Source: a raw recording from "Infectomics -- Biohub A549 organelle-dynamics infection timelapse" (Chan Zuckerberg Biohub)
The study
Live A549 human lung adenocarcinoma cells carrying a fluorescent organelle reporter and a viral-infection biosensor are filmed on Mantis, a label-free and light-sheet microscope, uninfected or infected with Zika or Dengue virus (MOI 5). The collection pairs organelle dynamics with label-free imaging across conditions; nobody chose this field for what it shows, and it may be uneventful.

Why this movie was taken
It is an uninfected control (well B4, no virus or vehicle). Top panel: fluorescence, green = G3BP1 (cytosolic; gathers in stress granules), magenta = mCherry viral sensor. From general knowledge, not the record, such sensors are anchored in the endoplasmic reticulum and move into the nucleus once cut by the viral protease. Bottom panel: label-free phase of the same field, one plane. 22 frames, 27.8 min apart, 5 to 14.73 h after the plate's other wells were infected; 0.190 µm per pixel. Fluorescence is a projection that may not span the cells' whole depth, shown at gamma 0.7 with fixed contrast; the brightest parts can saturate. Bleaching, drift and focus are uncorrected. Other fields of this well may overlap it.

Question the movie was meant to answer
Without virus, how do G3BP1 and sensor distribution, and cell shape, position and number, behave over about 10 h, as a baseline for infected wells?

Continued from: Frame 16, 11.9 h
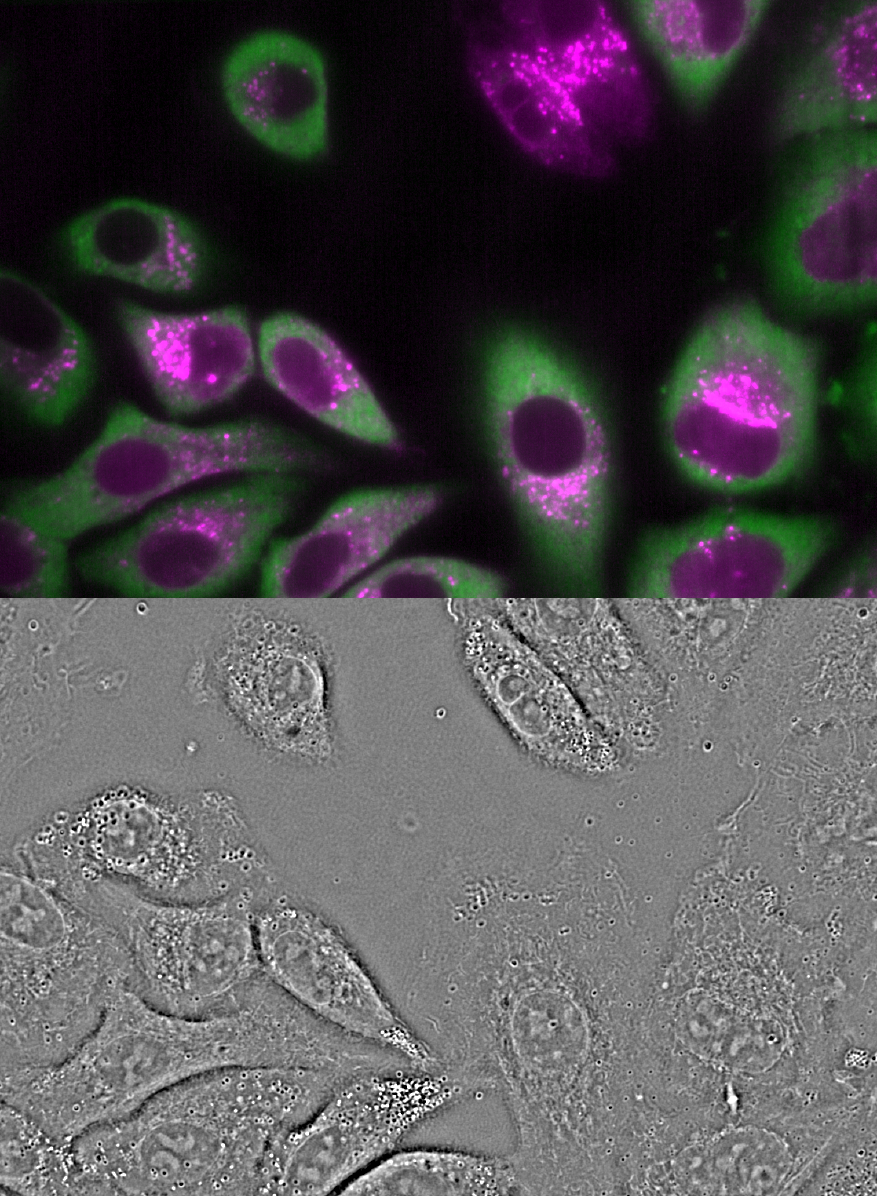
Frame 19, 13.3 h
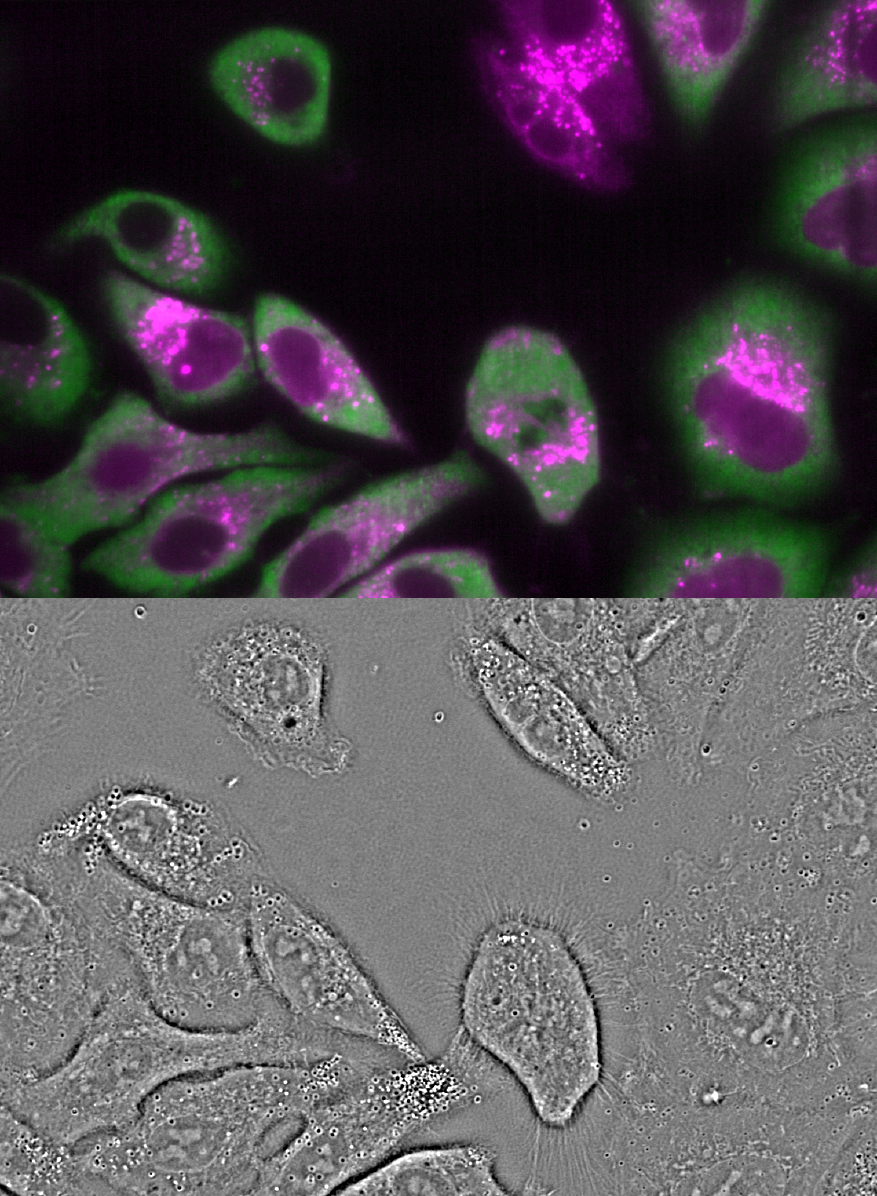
A fourth cell appears to enter mitosis: the spread cell between the left-hand group and the recently divided pair. Through 12.9 h it keeps a smooth nucleus that excludes G3BP1, while its sensor puncta draw in from a loose trail to a tight crescent against the envelope, probably by dynein transport as the cell prepares to divide. Within the next frame interval the nucleus disappears, G3BP1 floods its space around dark patches that are probably condensed chromosomes, and the spread margin pulls back to a dense fringe of retraction fibres. The cell is still tapered, so rounding is incomplete. G3BP1 forms no obvious granules.

The large cell's daughters have probably completed abscission. Sensor specks bridge the cleft through 12.4 h; by 12.9 h a single speck remains as the refractile body, probably the midbody, swings off the axis between the nuclei, and by 13.3 h that remnant lies to one side. Both keep nuclear mCherry, and the upper daughter's puncta loosen from a band against the nucleus into a broader cluster as it spreads.

In the left-hand group, the vesicle-rich cell with the dark nucleus builds a thick, sharp edge against the spreading daughter beside it, which probably confines it.

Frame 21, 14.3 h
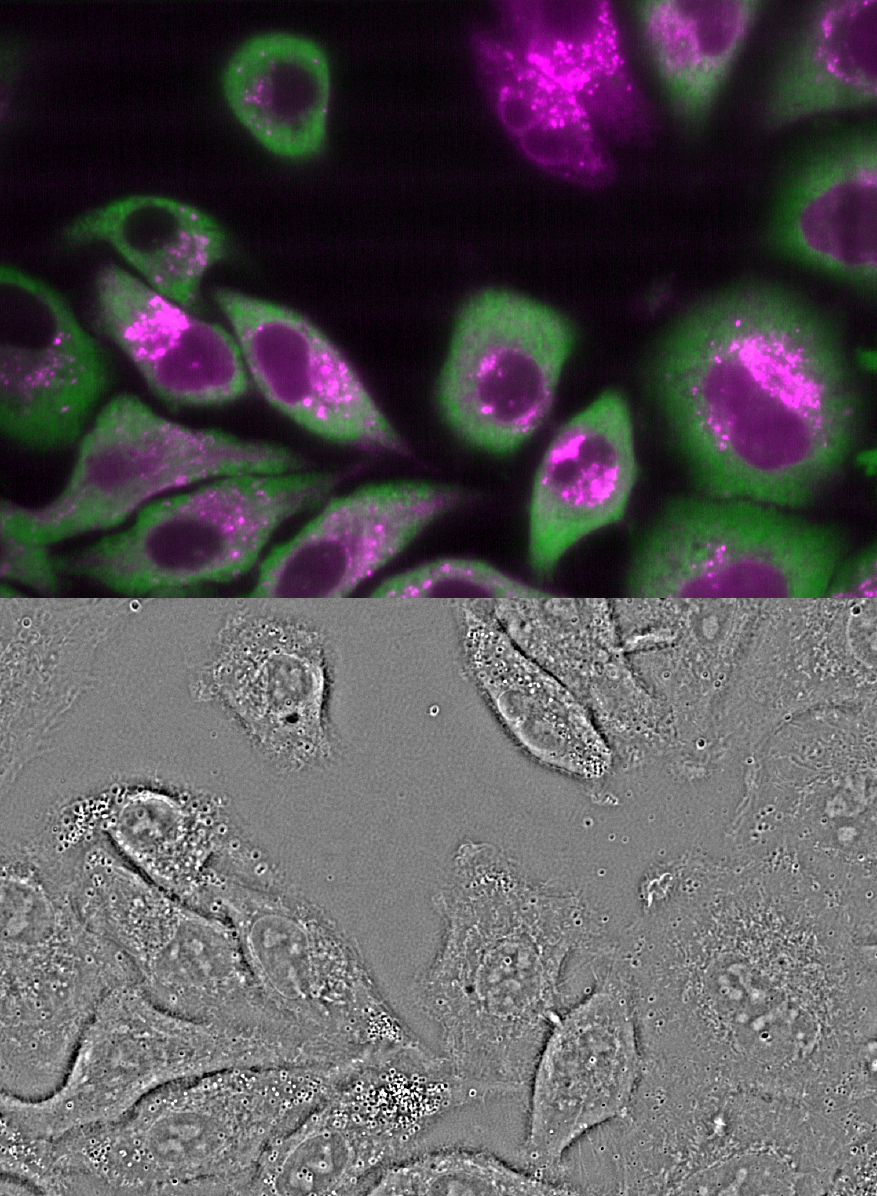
The fourth mitotic cell has divided, confirming the entry inferred at 13.3 h. By 13.8 h it is two compact spheres, each with dark chromosome masses surrounded by sensor puncta and with retraction fibres still marking the mother's footprint. By 14.3 h both daughters have re-spread, probably by rebuilding adhesions and protruding along those fibres. The upper sister is broad and thin; the lower is tapered and thicker-edged. A small refractile body at their contact is probably the midbody, so abscission may be incomplete.

Nuclei have re-formed and exclude G3BP1. Diffuse mCherry fills the upper sister's nucleus about a third more brightly than it filled the mother's before mitosis, although haze from clustered puncta may add to this; crowded puncta obscure the lower one's. The lower sister carries about twice the area of bright puncta, matching their bias toward that side of the mother at 13.3 h, so inheritance here probably follows organelle position rather than an exact count.

Neither daughter forms obvious G3BP1 granules. Very bright G3BP1 fragments reappear at the border beside the large cell's daughters, where a ragged bright neighbour had been seen earlier; they are too cut off to interpret.

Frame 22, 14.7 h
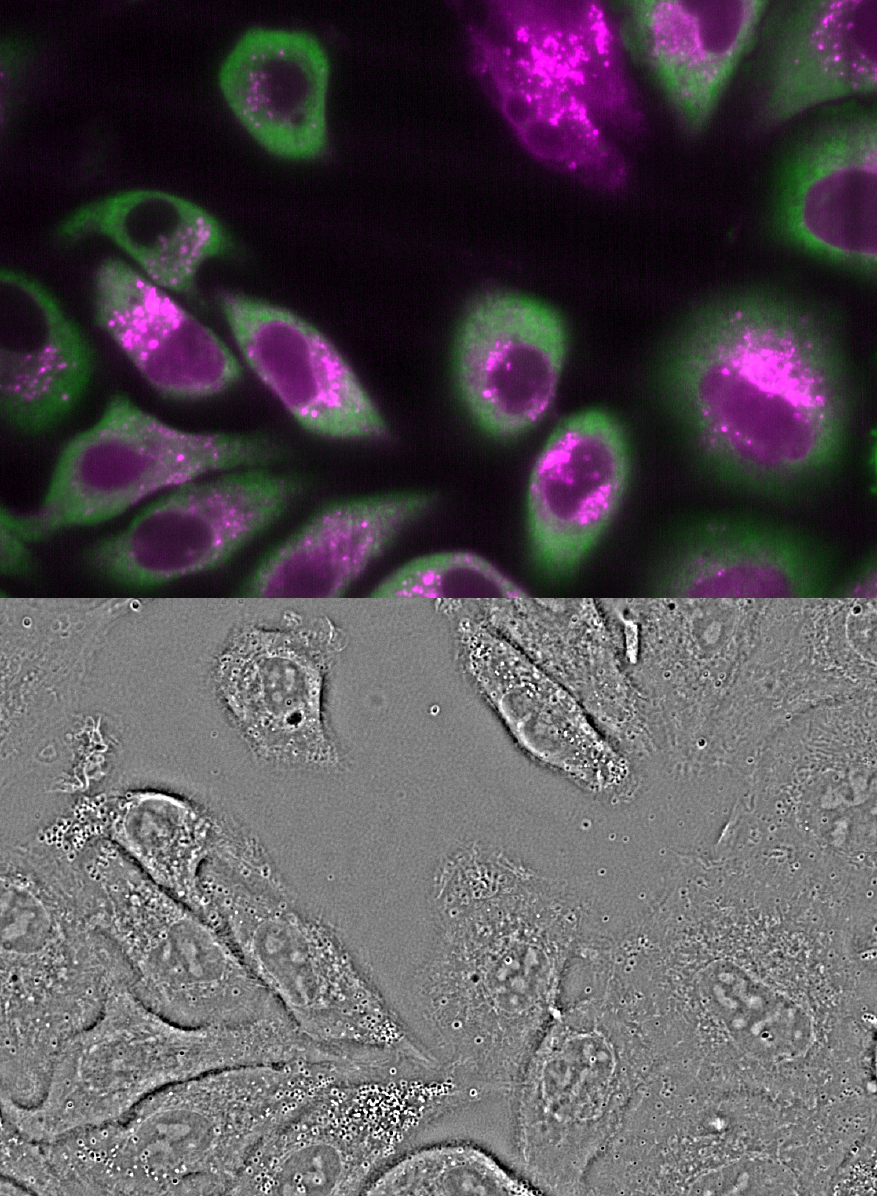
The newest daughters are settling into interphase, with the slower, lower sister now catching up. Its thick, tapered margin flattens in phase, probably as adhesions mature and cortical tension falls. Its sensor puncta, previously crowded over the nucleus, now sit mainly in two clusters on opposite sides. That exposes diffuse nuclear mCherry, resolving the uncertainty at 14.3 h: both sisters have it. The refractile body at their contact persists, so abscission may still be incomplete.

The sensor-only cell pushes its tip slightly farther over bare substrate. Small ragged pieces between cells again change place within one interval, too fast to follow. G3BP1 fades at several thin margins that phase shows still spread, so this is probably a focus change rather than retraction.

G3BP1 still forms no obvious granules. The baseline is therefore motile, dividing cells whose nuclear mCherry is already present and largely carried through division; in infected wells, only a rise well beyond this spread would suggest protease activity, with recent division and cell thickness taken into account.

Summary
These uninfected A549 cells crawl and divide by dismantling and rebuilding their adhesions and cytoskeleton, while G3BP1 stays dispersed. They withdraw tips and extend lamellae throughout, yet the field never becomes confluent. Four cells divide: one rounds and loses its nuclear boundary by 7.8 h and has two daughters by 8.7 h; a second rounds at 10.1 h and has divided by 10.6 h; the large cell is round at 10.6 h and split by 11.0 h; a fourth enters mitosis at 13.3 h and has divided by 13.8 h. Rounding cells leave retraction fibres, and their daughters usually re-spread within about an hour. When the nuclear boundary is lost, G3BP1 floods the former nuclear space around probable chromosomes and soluble mCherry disperses. As nuclei re-form, G3BP1 is excluded and mCherry returns. Sensor puncta, probably lysosomes or autophagic bodies, pass to both daughters and regroup beside their nuclei. No death is evident.

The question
The movie answers partly. G3BP1 remains diffuse, without obvious granules, from 5.0 to 14.7 h, even during mitosis (7.8, 10.6 and 13.3 h); compact bright G3BP1 spots do appear by 14.7 h in a Dengue-infected field of the same plate. The sensor is mostly punctate and perinuclear, but diffuse nuclear mCherry already varies several-fold between cells at 5.0 h, including all four mothers, and appears in daughters of all four divisions (9.2, 11.0, 11.5 and 14.3–14.7 h). Nuclear signal therefore cannot by itself indicate infection, although two nuclei in that infected field are at least about three times brighter than the dividing lineages' usual level here. Cells shift position modestly, change outline, and gain four by division, although border traffic prevents a true population count. This is one field, with uncorrected bleaching and focus and no stress challenge, so it cannot show that these cells' reporters would respond, or that events shorter than 28 min never occur.

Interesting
1. Nuclear mCherry seems to be carried through division more than created by it. In the first three divisions the daughters' nuclei hold about 0.7–1.4 times the mother's level; the fourth cell's daughters rise to about 1.2–1.9 times, although puncta and thickness add haze. The isolated upper cell stays dim without dividing. Confidence is moderate. Track total nuclear signal in three dimensions through division, with a cleavage-resistant sensor and immunoblots for free mCherry.

2. Refractile vesicles may be inherited unequally. The first dividing cell holds a dense cluster on one side at 5.0 h; at 9.2 h one daughter carries most of it, still packed near its tip at 14.7 h. The second dividing cell's smaller edge cluster also goes mainly to one sister by 11.0 h. This could make sisters differ in lipid stores, which flaviviruses exploit in other work. Confidence is moderate for the asymmetry, low for identity. Stain for neutral lipid and ABCA3 across many divisions.

3. A sensor-only cell shows a second, smaller round compartment beside its nucleus from about 6.9 h, persisting to 14.7 h. The sensor rims it as it rims the nucleus, which favours a nuclear lobe or micronucleus over a vacuole, but reticulum pressed around a vacuole could look alike; confidence is low. DNA, lamin and LAMP1 labels would distinguish them.

